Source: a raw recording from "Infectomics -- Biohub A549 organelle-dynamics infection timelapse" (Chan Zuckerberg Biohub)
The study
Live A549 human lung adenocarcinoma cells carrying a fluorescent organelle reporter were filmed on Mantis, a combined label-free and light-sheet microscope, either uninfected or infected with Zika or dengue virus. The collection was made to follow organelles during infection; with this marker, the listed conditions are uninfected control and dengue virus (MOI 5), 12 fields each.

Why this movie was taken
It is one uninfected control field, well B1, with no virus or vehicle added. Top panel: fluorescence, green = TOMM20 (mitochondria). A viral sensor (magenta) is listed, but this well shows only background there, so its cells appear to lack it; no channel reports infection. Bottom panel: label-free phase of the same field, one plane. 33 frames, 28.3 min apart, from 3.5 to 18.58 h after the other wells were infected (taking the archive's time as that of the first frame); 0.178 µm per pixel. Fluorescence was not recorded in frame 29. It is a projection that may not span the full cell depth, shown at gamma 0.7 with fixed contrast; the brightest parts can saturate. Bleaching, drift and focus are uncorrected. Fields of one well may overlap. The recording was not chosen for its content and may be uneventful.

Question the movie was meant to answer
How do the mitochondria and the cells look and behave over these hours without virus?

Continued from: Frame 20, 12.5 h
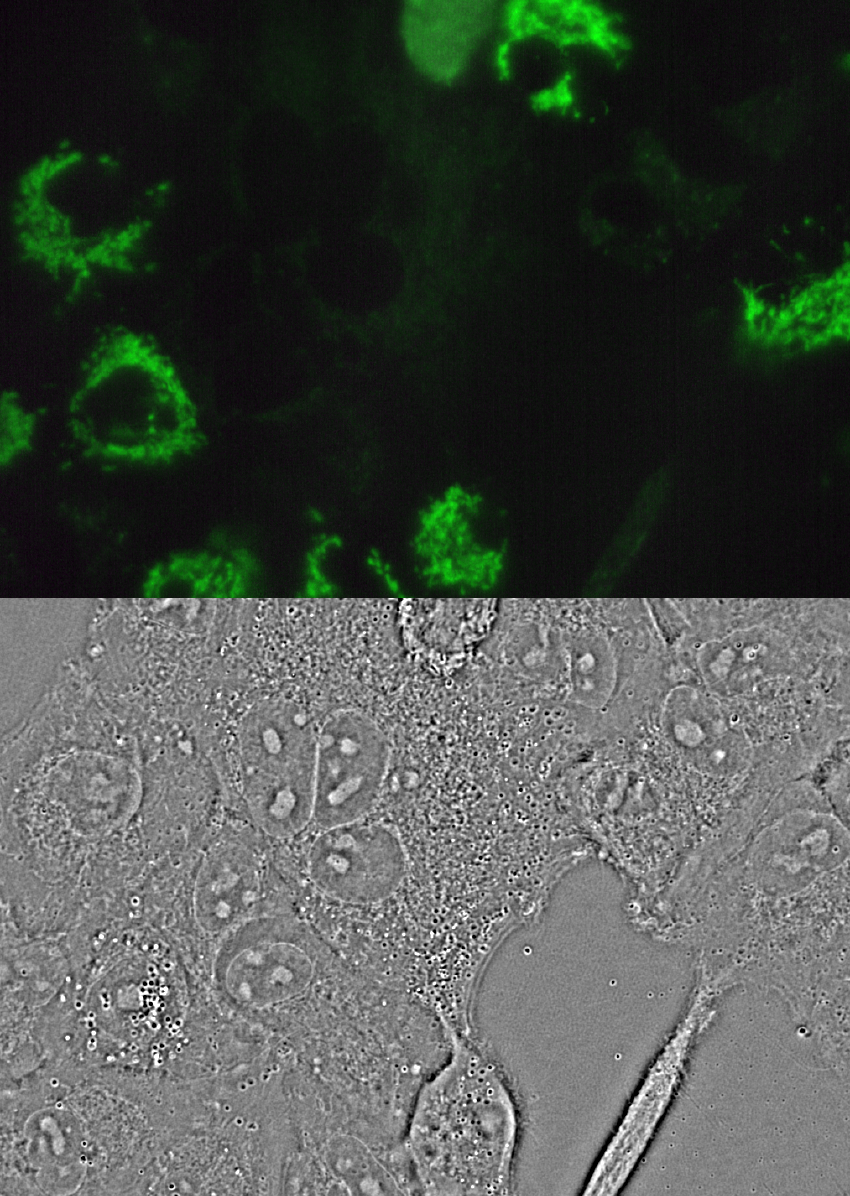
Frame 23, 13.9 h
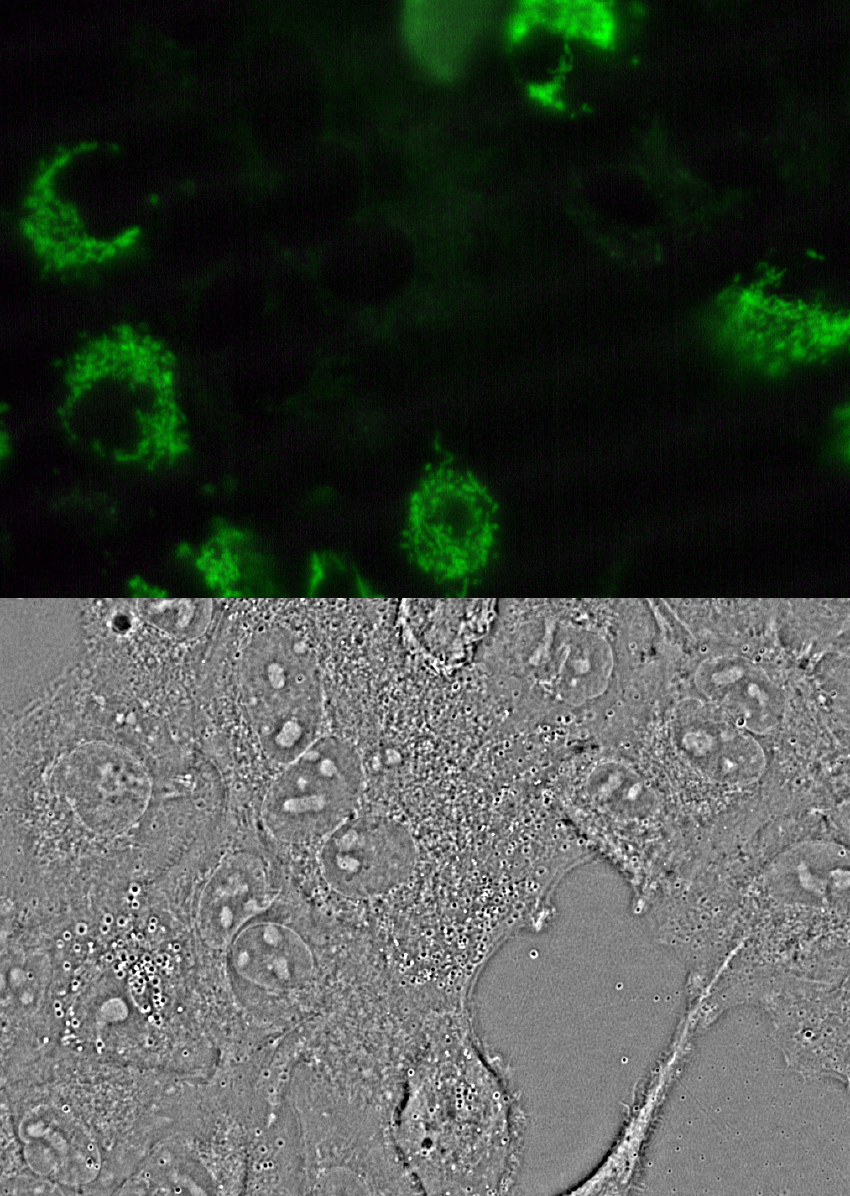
The gap-edge cell reverses its withdrawal from the central patch. Its stalk shortens and broadens by 12.9 h and is absorbed by 13.4 h as the cell draws up against the patch, so the last note's retraction was temporary. The cell's surface turns knobbly at that point, probably blebbing or ruffling under tension, then flattens by 13.9 h. Its mitochondria go from a disc to an open ring, then a dense ring of distinct short tubules, with one reaching toward the patch. These changes fit re-spreading around an interphase nucleus, though focus could contribute.

The spindle cell's body thins and bends while its tip lengthens along the opposite margin, suggesting that this contact is now holding under tension.

In the central patch, two nuclei that were pressed side by side slide into a chain, probably moved by microtubule motors or actomyosin forces. In the granule-rich cell, granules cluster to one side of the nucleus and the mitochondrial ring becomes lopsided. I see no division, death or general fragmentation.

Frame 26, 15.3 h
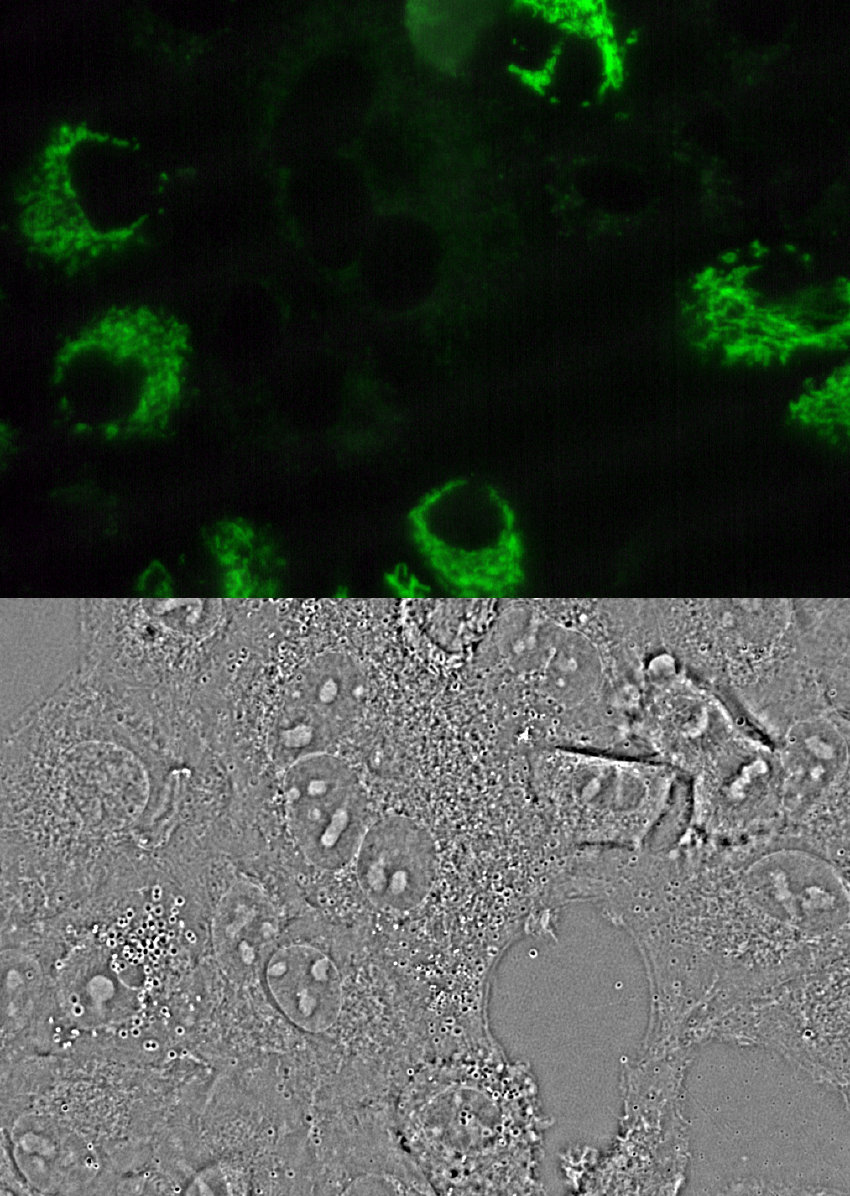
A cell at the gap's upper right margin very probably divides, while cells lower down spread. It is the neighbour of the ruffle-edged cell. At 14.3 h its nucleus is enlarged and its nucleoli are fading, as in prophase; by 14.8 h no nucleus can be seen and the cytoplasm is striated, so the envelope has probably broken down. At 15.3 h the cell is thick and tense, with a rounded bleb at one end, and holds two compact, bright bars about 10 µm apart, most likely the separated chromosome sets of late anaphase or telophase. Blebbing at a pole fits high cortical pressure late in division. The ruffle-edged cell beside it draws into an oval and then has straight, thick borders, but it keeps its nucleus and nucleoli; it probably contracts or is pulled as its neighbour changes shape.

The gap-edge cell briefly forms another neck at 14.3 to 14.8 h, then flattens by 15.3 h. Its mitochondria open from a crowded disc into a ring, thicker on one side, around a clear interphase nucleus, consistent with the flattening rather than fragmentation.

The spindle cell's taut process broadens, with a ruffle beside it at 14.8 h; by 15.3 h a wide, thin sheet separates the two open spaces. Lamellipodial spreading probably turned the strained tether into a broader contact. The right-edge cell keeps its tubular mitochondria.

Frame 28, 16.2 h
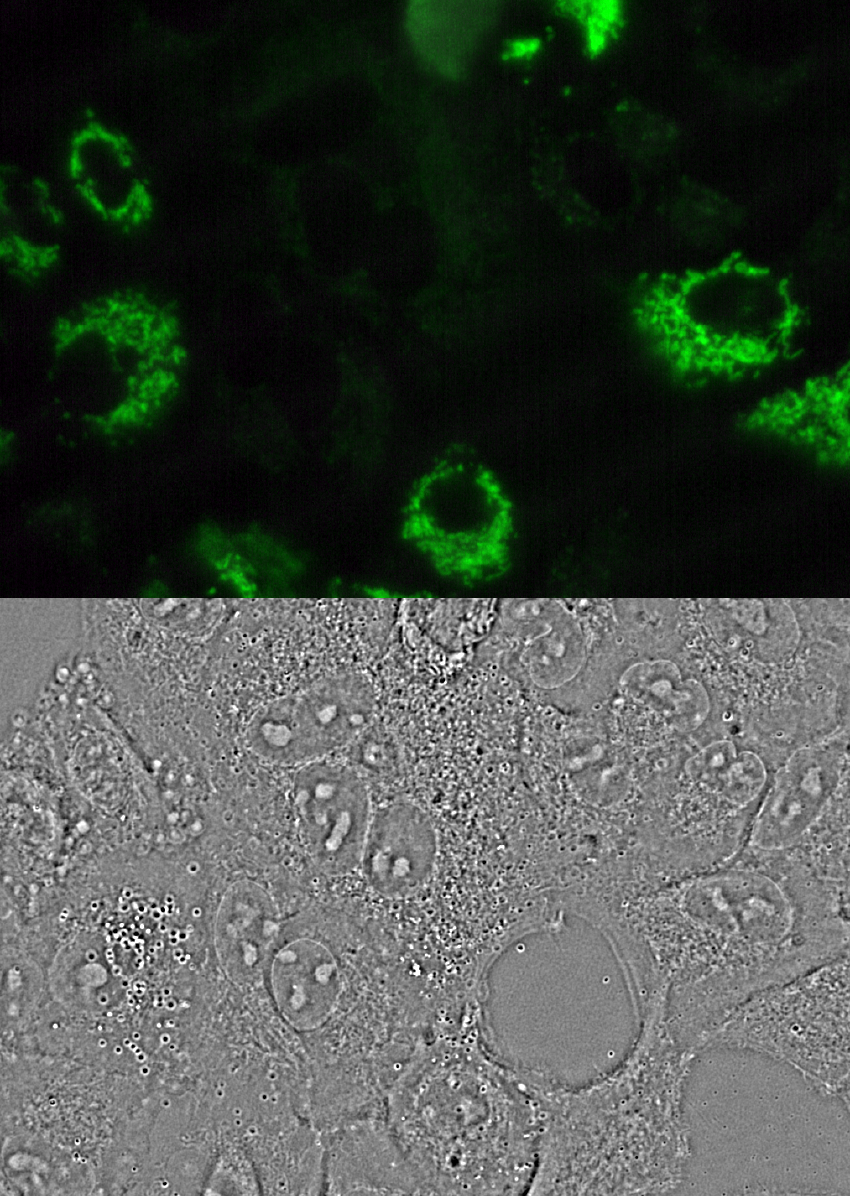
The mid-left cell very probably divides as well. At 15.3 h its nucleus was granular without prominent nucleoli, which in hindsight suggests chromatin condensation. By 15.8 h the cell is a smooth sphere, its mitochondria pushed around a dark centre that probably holds the spindle and chromosomes. By 16.2 h two cells with separate mitochondrial groups lie there, one forming a small ring. Each daughter has therefore probably inherited part of the network. Cleavage fell between frames, but the blebs along both cells fit cortical tension and re-spreading after mitosis.

At the gap's upper right margin, the division seen at 15.3 h is confirmed: by 15.8 h two interphase nuclei lie flat where there was one, each with several small nucleolus-like bodies, and by 16.2 h both are indented or lobed, as newly rebuilt nuclei often are. Each has its own faint mitochondrial group beside it, so both daughters kept mitochondria. The ruffle-edged cell has relaxed with its nucleus intact, so its contraction was reversible. The sheet beside the spindle cell's old contact fills the gap's lower arm, leaving a rounded hole with a smooth, probably tensed rim. In the right-edge cell, mitochondria surround the nucleus more fully and look shorter, though focus may contribute.

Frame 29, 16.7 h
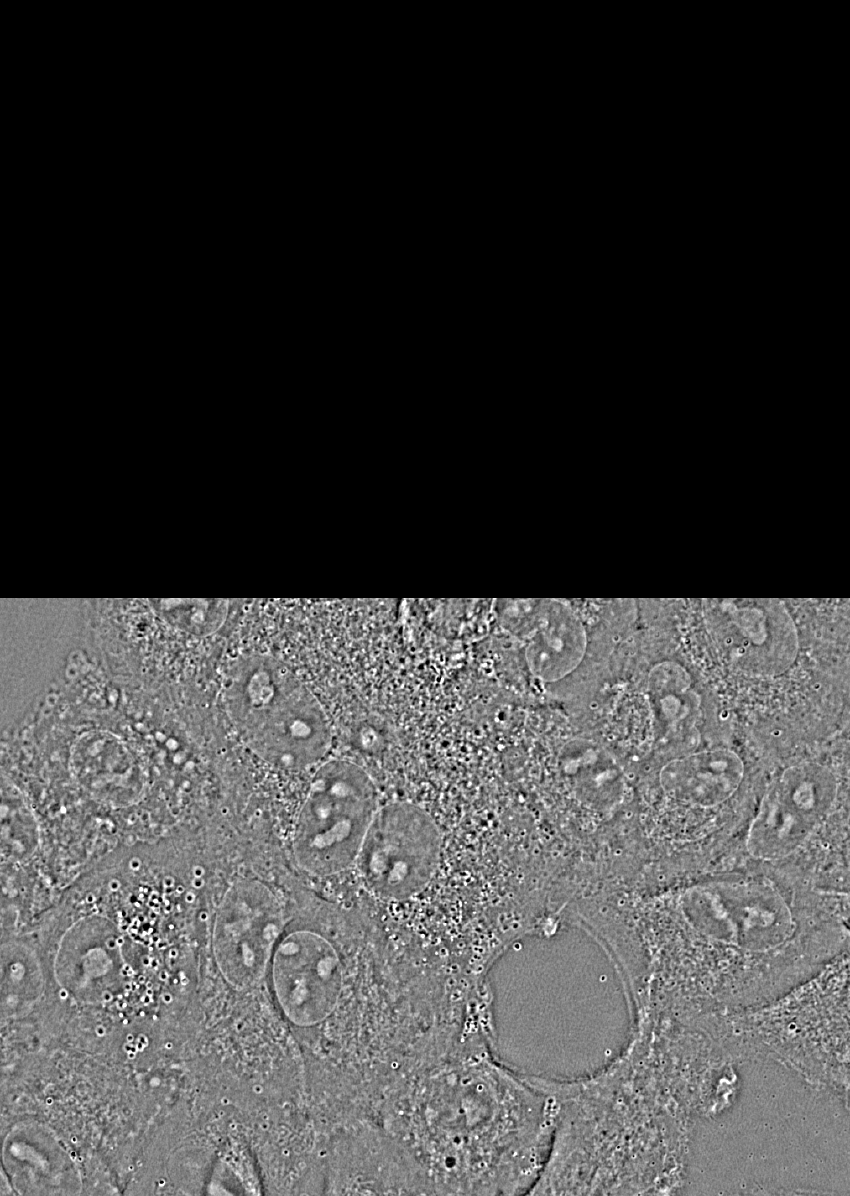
The probable daughters of the mid-left division settle back into interphase, which strengthens the earlier reading of mitosis. Most of the blebs along their borders are gone, and both cells lie flatter. The upper daughter now has a round, smooth-edged nucleus with several nucleolus-like bodies, and a second nucleus is visible beside it at the field edge. This fits nuclear envelope reassembly and the return of rRNA transcription after mitosis, as cortical tension falls and adhesions re-form.

The upper-right daughters, about one interval older, are recovering too. One deeply lobed nucleus has become a smooth oval, probably as its rebuilt envelope expands while chromatin decondenses. Its sister remains lobed next to a granule cluster, so the recovery is uneven, and pressure from the surrounding cytoplasm may help keep it indented.

The rounded hole barely changes, so its rim is not closing quickly. Beyond it, the sheet pushes a little into the lower-right space with a small ruffle at its edge.

Fluorescence was not recorded here, so mitochondrial inheritance and shape cannot be followed.

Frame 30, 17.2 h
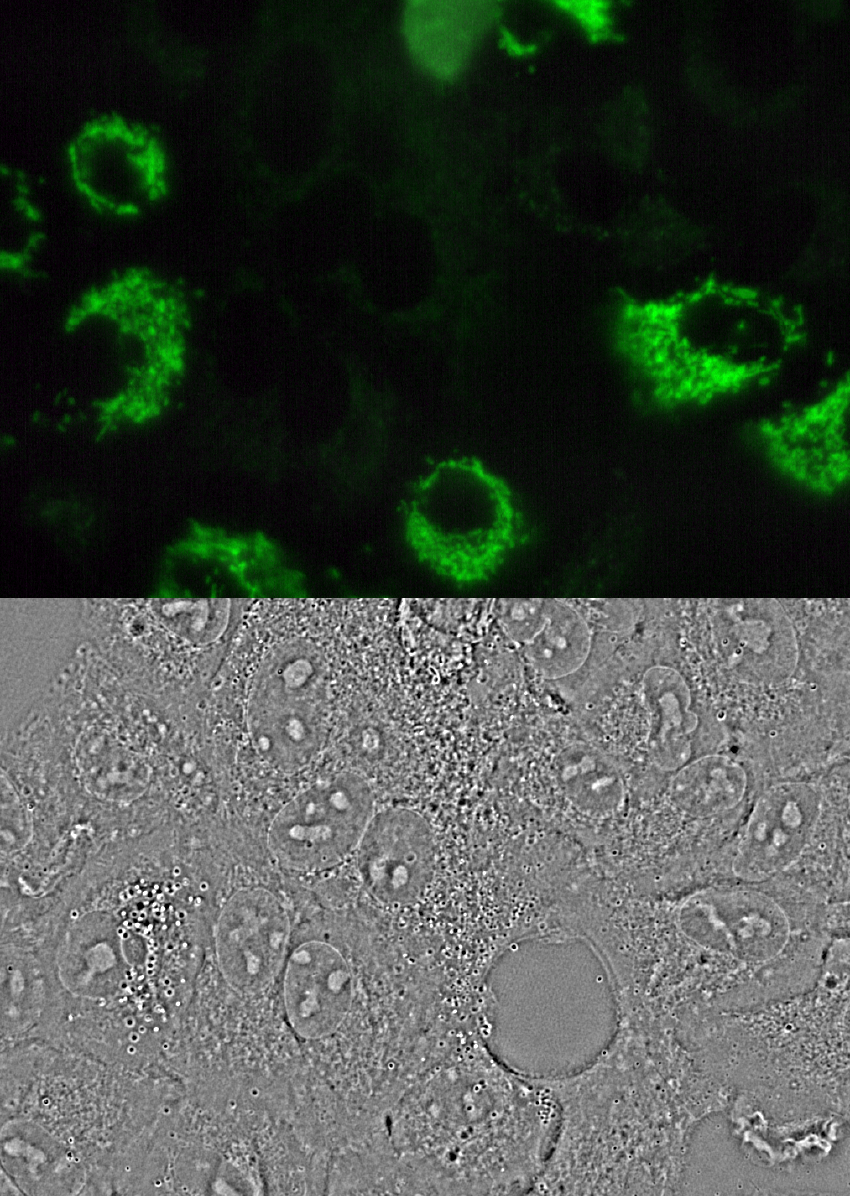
Both probable daughters of the mid-left division carry labelled mitochondria. The upper one has a complete ring of short tubules around its interphase nucleus and the other has a partial arc at the field edge, so each has kept part of the network through re-spreading. A new curved ruffle beside them shows that their margins remain active.

Cells bordering the lower-right space spread fastest. A thin, granule-poor lamella now covers part of it, with a thick ruffle at its front, probably where actin-driven protrusion outpaces adhesion and the edge folds up. The rounded hole is closing too: its area has fallen by about a quarter or more since 16.2 h, from roughly 650 to 450 µm², while its rim stays smooth and round. An even inward advance fits a tensed rim, lamellipodia too thin to see, or both.

In the granule-rich cell, mitochondria form a dense crescent beside the nucleus, overlapping the refractile granules in projection; this weakens my earlier idea that those granules exclude them. The right-edge cell keeps a dense mass on one side of its nucleus and fine tubules around the other. No general fragmentation or death is visible.

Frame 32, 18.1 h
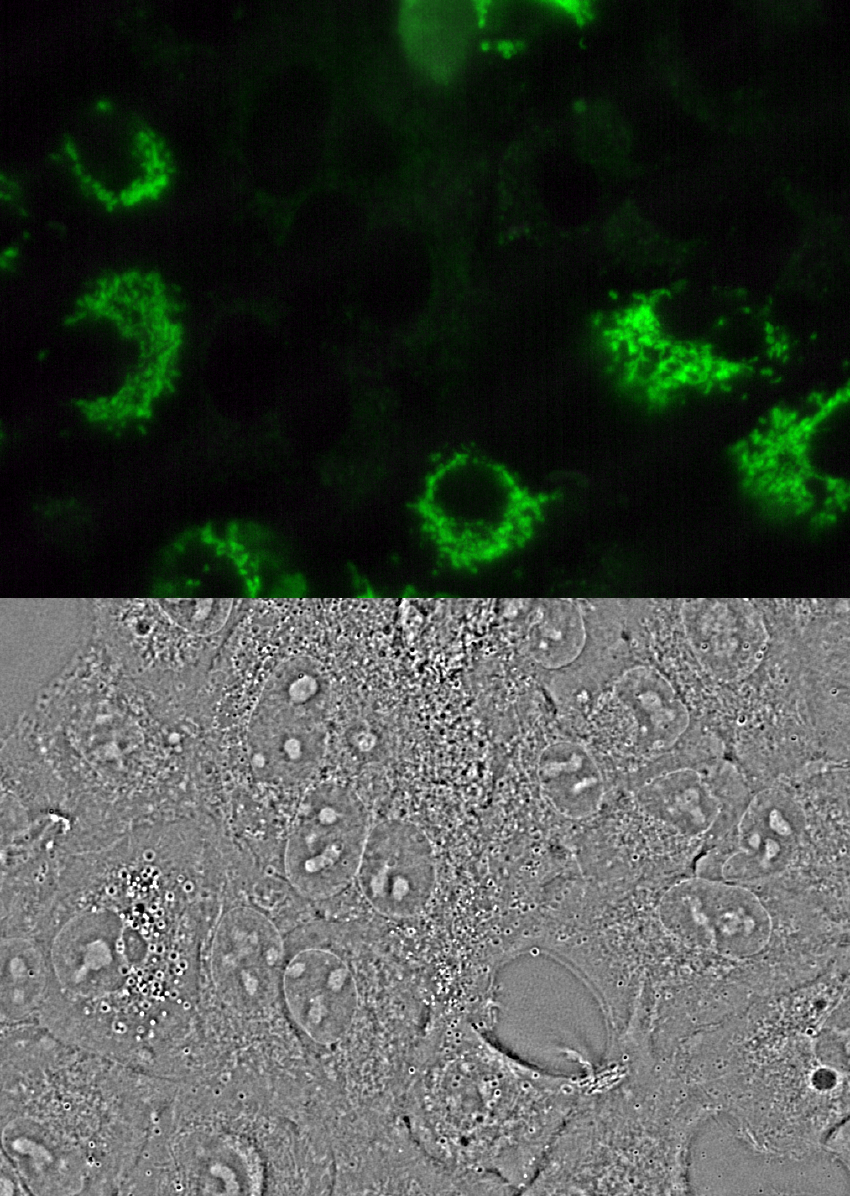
One cell near the upper right may be entering prophase. Its large, irregular nucleolus is still clear at 17.6 h, but by 18.1 h the nucleus is evenly granular within a visible envelope, as in the mid-left cell before its division. Chromatin condensation and nucleolar disassembly are likely, though a focal shift could contribute; no rounding is visible yet.

Cells around the rounded hole keep closing it at about the same pace, by roughly another third within the hour. A thin, curved fold extends from its lower rim by 17.6 h, then gives way to a compact stack of ruffles as the hole narrows, suggesting lamellipodial advance followed by folding of poorly attached membrane. The thick ruffle at the lower-right space has subsided.

A bright cell moves in from the field edge, its mitochondria bending around its nucleus and a large dark vacuole, possibly a macropinosome. In the right-edge cell, the mitochondrial arc beyond the nucleus thins into short, scattered pieces, and the upper daughter's ring opens. These are local rearrangements, perhaps partly focal; other cells show no matching fragmentation.

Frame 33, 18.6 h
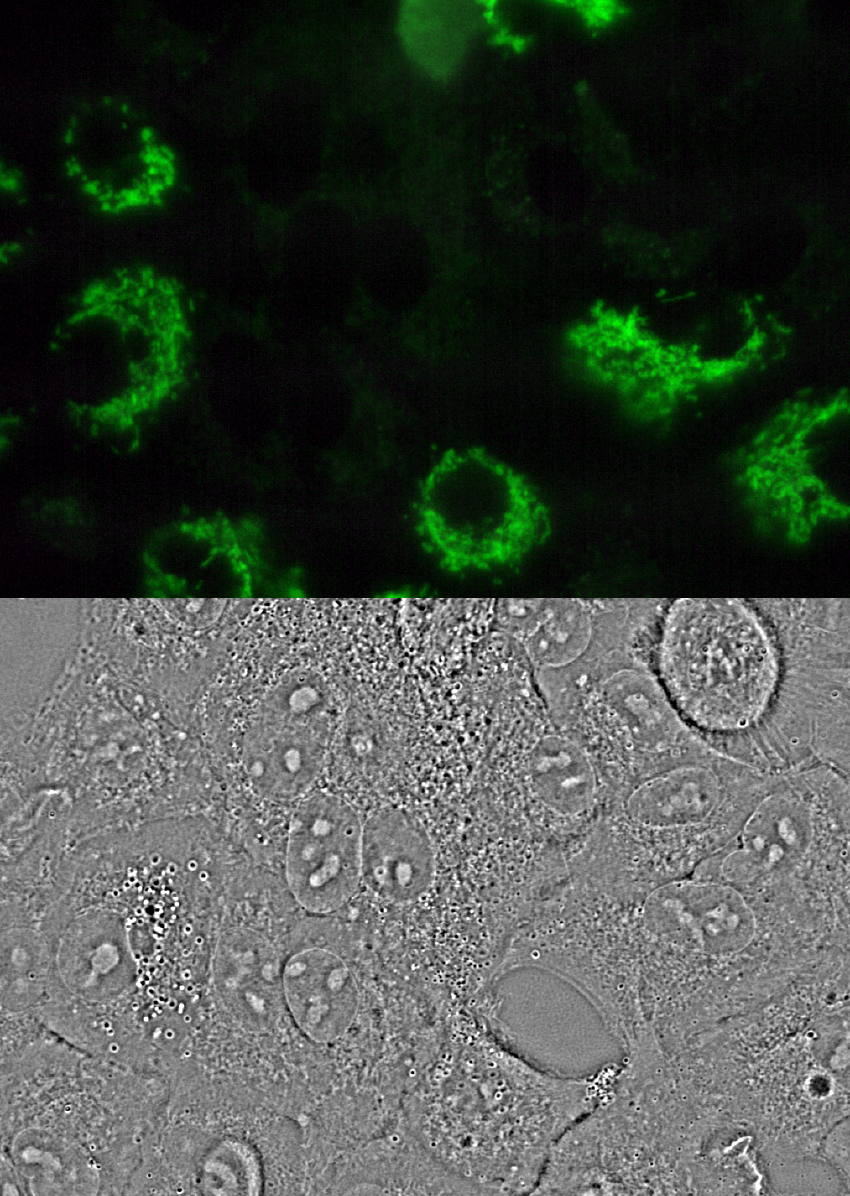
The upper-right cell has entered mitosis, confirming the suspected prophase. Within one interval it rounds into a thick, sharply bordered oval, and its nuclear envelope and nucleoli are no longer visible. Short bars near its centre are probably condensed chromosomes, perhaps aligning, but I cannot stage them securely and no cleavage is visible. Fine strands radiating from its border onto the substrate look like retraction fibres, which in other cells help orient the spindle and guide re-spreading. Its reporter is too dim to follow mitochondrial inheritance.

In the right-edge cell, the scattered mitochondrial pieces are replaced by a continuous band curving under the nucleus, with a long, thin tubule nearby. The earlier thinning was therefore local and reversible, or partly focal. A lamella with a fresh ruffle covers much of the lower-right space, while the rounded hole mainly changes shape. Over these hours, uninfected cells have kept moving and dividing, with perinuclear mitochondria that rearrange without general fragmentation.

